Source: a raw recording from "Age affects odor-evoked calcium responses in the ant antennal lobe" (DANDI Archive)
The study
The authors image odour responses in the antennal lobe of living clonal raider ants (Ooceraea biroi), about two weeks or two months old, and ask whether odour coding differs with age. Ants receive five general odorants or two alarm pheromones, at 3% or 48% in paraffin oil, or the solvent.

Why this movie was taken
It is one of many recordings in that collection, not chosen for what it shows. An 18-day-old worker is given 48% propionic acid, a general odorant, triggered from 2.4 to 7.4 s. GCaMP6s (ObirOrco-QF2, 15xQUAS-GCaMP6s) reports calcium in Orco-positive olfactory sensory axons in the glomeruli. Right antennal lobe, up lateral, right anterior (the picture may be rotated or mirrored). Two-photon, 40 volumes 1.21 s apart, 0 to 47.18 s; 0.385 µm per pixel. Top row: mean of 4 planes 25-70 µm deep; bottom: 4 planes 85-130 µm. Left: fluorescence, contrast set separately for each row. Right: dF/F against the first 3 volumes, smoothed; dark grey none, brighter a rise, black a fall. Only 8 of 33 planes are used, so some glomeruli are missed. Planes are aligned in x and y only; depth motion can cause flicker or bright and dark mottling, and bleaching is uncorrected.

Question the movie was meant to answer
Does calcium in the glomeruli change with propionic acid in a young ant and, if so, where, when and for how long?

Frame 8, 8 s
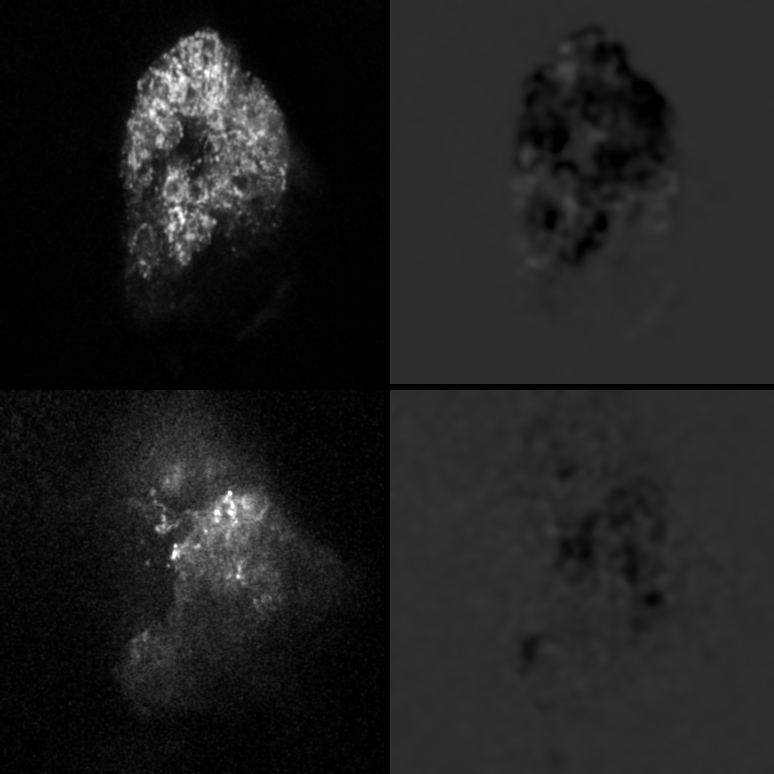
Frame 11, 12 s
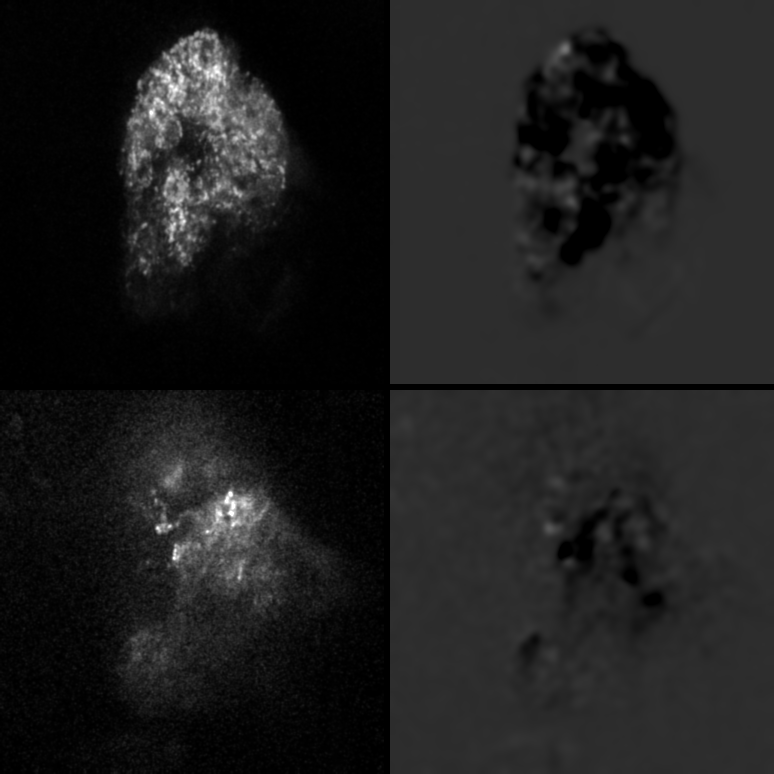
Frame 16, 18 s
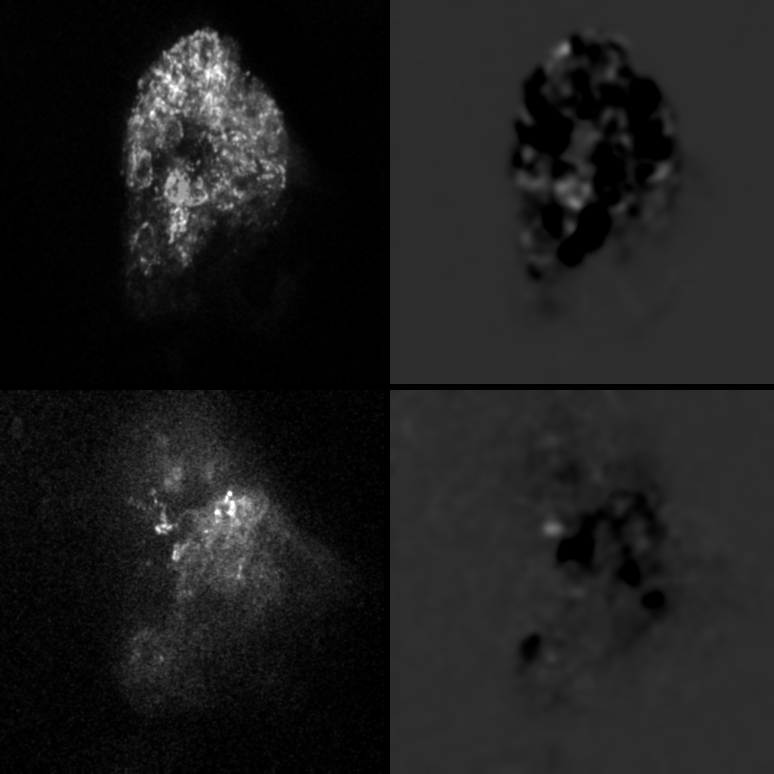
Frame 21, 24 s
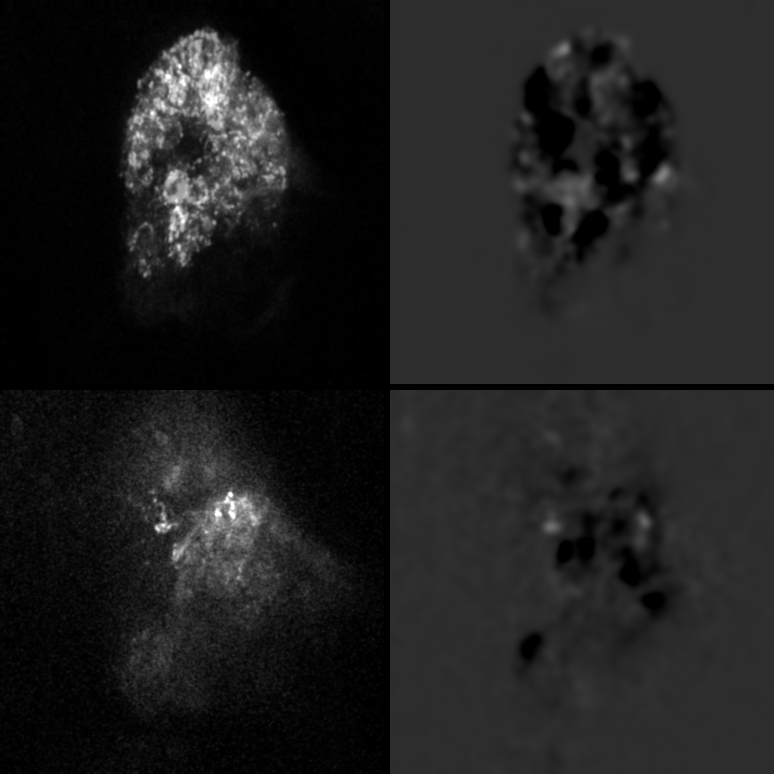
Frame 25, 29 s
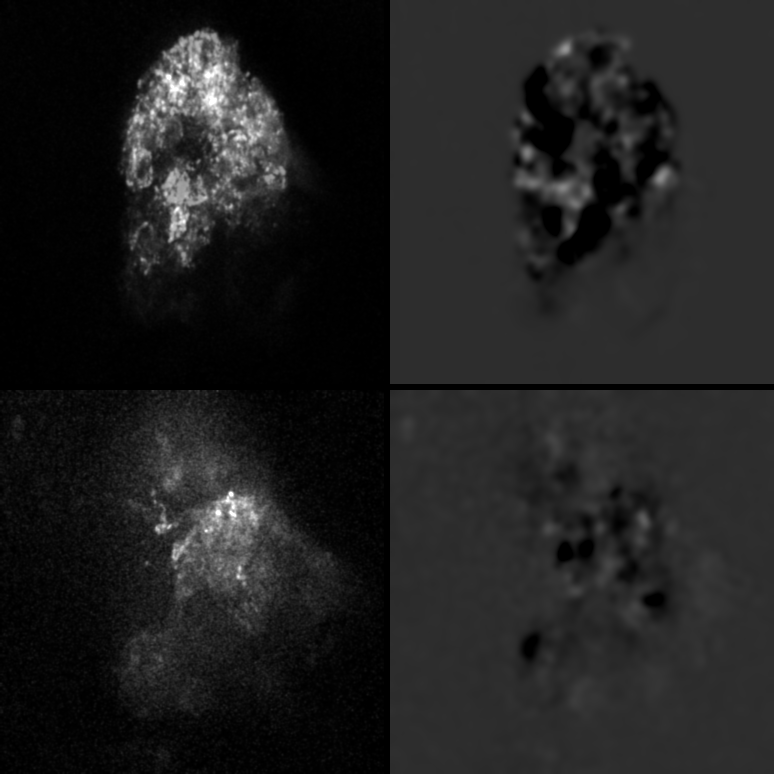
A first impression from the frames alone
Broad, slow, largely reversible fall in GCaMP6s signal after propionic acid, with no excited glomerulus at onset. Seen: the superficial cluster dims slightly at 6 s and clearly by 8 s. It is darkest near 14-15 s, about 7 s after the odour command ended, and recovers most of the loss by about 33 s. The fall and recovery outlast several depth shifts, and the notes found them between volumes with matching outlines. Bleaching cannot produce the recovery. Known: GABAergic presynaptic inhibition and odour-silenced spontaneous firing both occur in fly sensory neurons, and small acids are often sensed by ionotropic receptors this label may miss. Inference: suppression is still deepening after a 5 s odour, which fits lingering acid or slow recovery of the neurons somewhat better than inhibition locked to the odour. A cause the notes did not consider is pH: GCaMP fluorescence falls in acid, and concentrated propionic acid can cross membranes, so an acidified antenna or terminal could dim the signal or silence firing. The brain is remote from the antenna and buffered, so a direct pH effect on the terminals seems less likely. A suppressive, lobe-wide code for an acid would be notable.

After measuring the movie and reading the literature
Concentrated propionic acid broadly dims ant smell glomeruli
In four of four recordings from three young raider ants given concentrated propionic acid, the glow of a calcium sensor in most of the upper smell-sensing nerve endings faded by about 17 to 29% over 15 to 27 seconds and then partly returned, but the cause is untested and no solvent recording was available for comparison.

What could not be tested comes first. There was no solvent recording, no calcium-insensitive label, and only 8 of 33 planes. Odour specificity rests on one ethylpyrazine trial; 3-hexanone excites the lobe so strongly that a fall would be masked.

Within those limits, the dimming is real. Superficial glomeruli fade to about -26% at 14.5 s in the main movie and return to about -10% by 31-36 s. Nearly nine tenths of that cluster is below -10% at the trough. The same fall with partial return appears in 4 of 4 propionic acid trials from three ants, with median troughs of 17-29%. No sustained onset excitation above 10% covers more than 0.2% of any mask in these trials, whereas the same measure finds 51% of the deep mask with 3-hexanone.

Depth flicker does not explain it readily. Regressing out early flicker leaves losses of 12-23% in volumes 10-14 in the four trials, against 7% with ethylpyrazine. In fixed pixels whose texture still matches baseline, 88, 33, 73 and 66% recover by more than three points, against 1% with ethylpyrazine. A larger slow shift or deformation remains possible, because each panel averages four widely spaced planes.

Several measurements narrow the first reader's account. The decline before 7 s is little different from ethylpyrazine, so frame 6 is not a secure onset. Acceleration at 7-12 s occurs in only 1 of 4 superficial panels. Ethylpyrazine drifts to -18%, so size alone is not evidence; the early trough and recovery are. Recovery is incomplete in at least 3 of 4, and deep planes do not return to baseline in any. Maps of the fall agree beyond shifted controls in 4 of 6 pairs, not all.

The best reading, about 60%, is reduced resting calcium in many Orco sensory terminals. Seen: dimming and return. Untested: that it is calcium, and its cause. Odour-lowered receptor activity and GABA-B inhibition of sensory terminals are both established in flies; acid quenching is a further, less likely possibility.

The source paper reports a very small negative deflection in two glomeruli with propionic acid in young ants, and excitation of G4. Its maximum projections and positive threshold would hide a broad fall, and its Figure S3 could not be seen. Fly Orco axons already show negative responses to propanoic acid in some glomeruli. What remains new is the extent across superficial glomeruli and the slow trough after the puff. The decisive step is 33-plane registration of all propionic acid and paraffin oil trials, at both doses and ages.

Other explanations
1) Bleaching or slow drift: surely contributes. Ethylpyrazine ends at -18%, as large as some propionic acid troughs, so amplitude alone proves nothing. It does not explain an early trough with recovery in 4 of 4 superficial panels. It could explain much of the deep-plane loss, the fall before 7 s and the residual loss. About 5% as sole cause of the superficial dip.
2) Depth motion, including acid-evoked brain movement: about 15%. For: texture drifts, single spots brighten or darken lastingly, deep planes stay down, one movie has a motion spike. Against: texture-matched windows and depth-flicker regression give the same fall in 4 of 4. The regression uses only early flicker and cannot remove a larger, slow shift or deformation.
3) Acid quenching of GCaMP in the terminals: about 10%. Against: patchy fall and distance from the antenna (inference). Not testable here.
4) Air-puff or solvent effect: about 5-10%. One ethylpyrazine puff lacks the dip; the paper says each ant had a constant baseline with paraffin oil at the start. No solvent movie seen.
5) After-effect of a preceding trial: about 5%. Order was randomised, but the preceding odours are unknown here.
6) Presynaptic inhibition versus direct receptor or antennal inhibition: both lie within the main explanation and are not separated.

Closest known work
Nearest: PMC5960692 (opened): fly Orco-Gal4 GCaMP in sensory axons; acetic and propanoic acid (1:200) 'induced negative responses in some glomeruli during the stimulus', sometimes followed by off rises. Same odour, label class and sign; differs in species, dose, extent and timing.
PMC11265976 (opened): same preparation and odour; a very small negative deflection in two glomeruli, not described as lobe-wide.
PMC5676773 (opened): fly odours lower constitutive receptor activity, basal firing and GCaMP6m in glomeruli; a mechanism, no lobe-wide acid effect in the passages read.
PMC6416470 (opened): GABA-B inhibition of fly sensory terminals by odour mixtures; rival mechanism.
PMC2841603 (opened): Camponotus, 12% of responses are slow calcium decreases; projection neurons, no acids tested.
PMC9065313 (not opened, abstract): cockroach acid-tuned neurons are Orco-negative, paired with Orco-positive ones.
Left as new: the near lobe-wide superficial extent and the slow trough after the puff in ants.

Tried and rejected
Bleaching alone: rejected by recovery (4 of 4 superficial), not by acceleration, which is seen in 1 of 4. Depth flicker alone: regression changes the volume 10-14 loss by less than 1 point in every trial. Could the averaging or projection produce it? The panels are means of 4 planes 15 µm apart, so a slow depth shift could swap bright tissue between and out of planes; the checks make this unlikely but only 33-plane data can exclude it. The dF/F panel exaggerates the effect (black is already -25%, baseline of 3 volumes), so fluorescence was measured instead; dropping volume 1 from the baseline gives the same result. Claims withdrawn: 'absent in 2 of 2 other odours' (3-hexanone is uninformative); 'accelerates' as a general feature; frame 6 as onset; 'largely reversible' for all trials. Late rises such as +80% in ant B are not claimed as delayed excitation. Map match is not claimed as a reproducible glomerular code: 4 of 6 pairs.

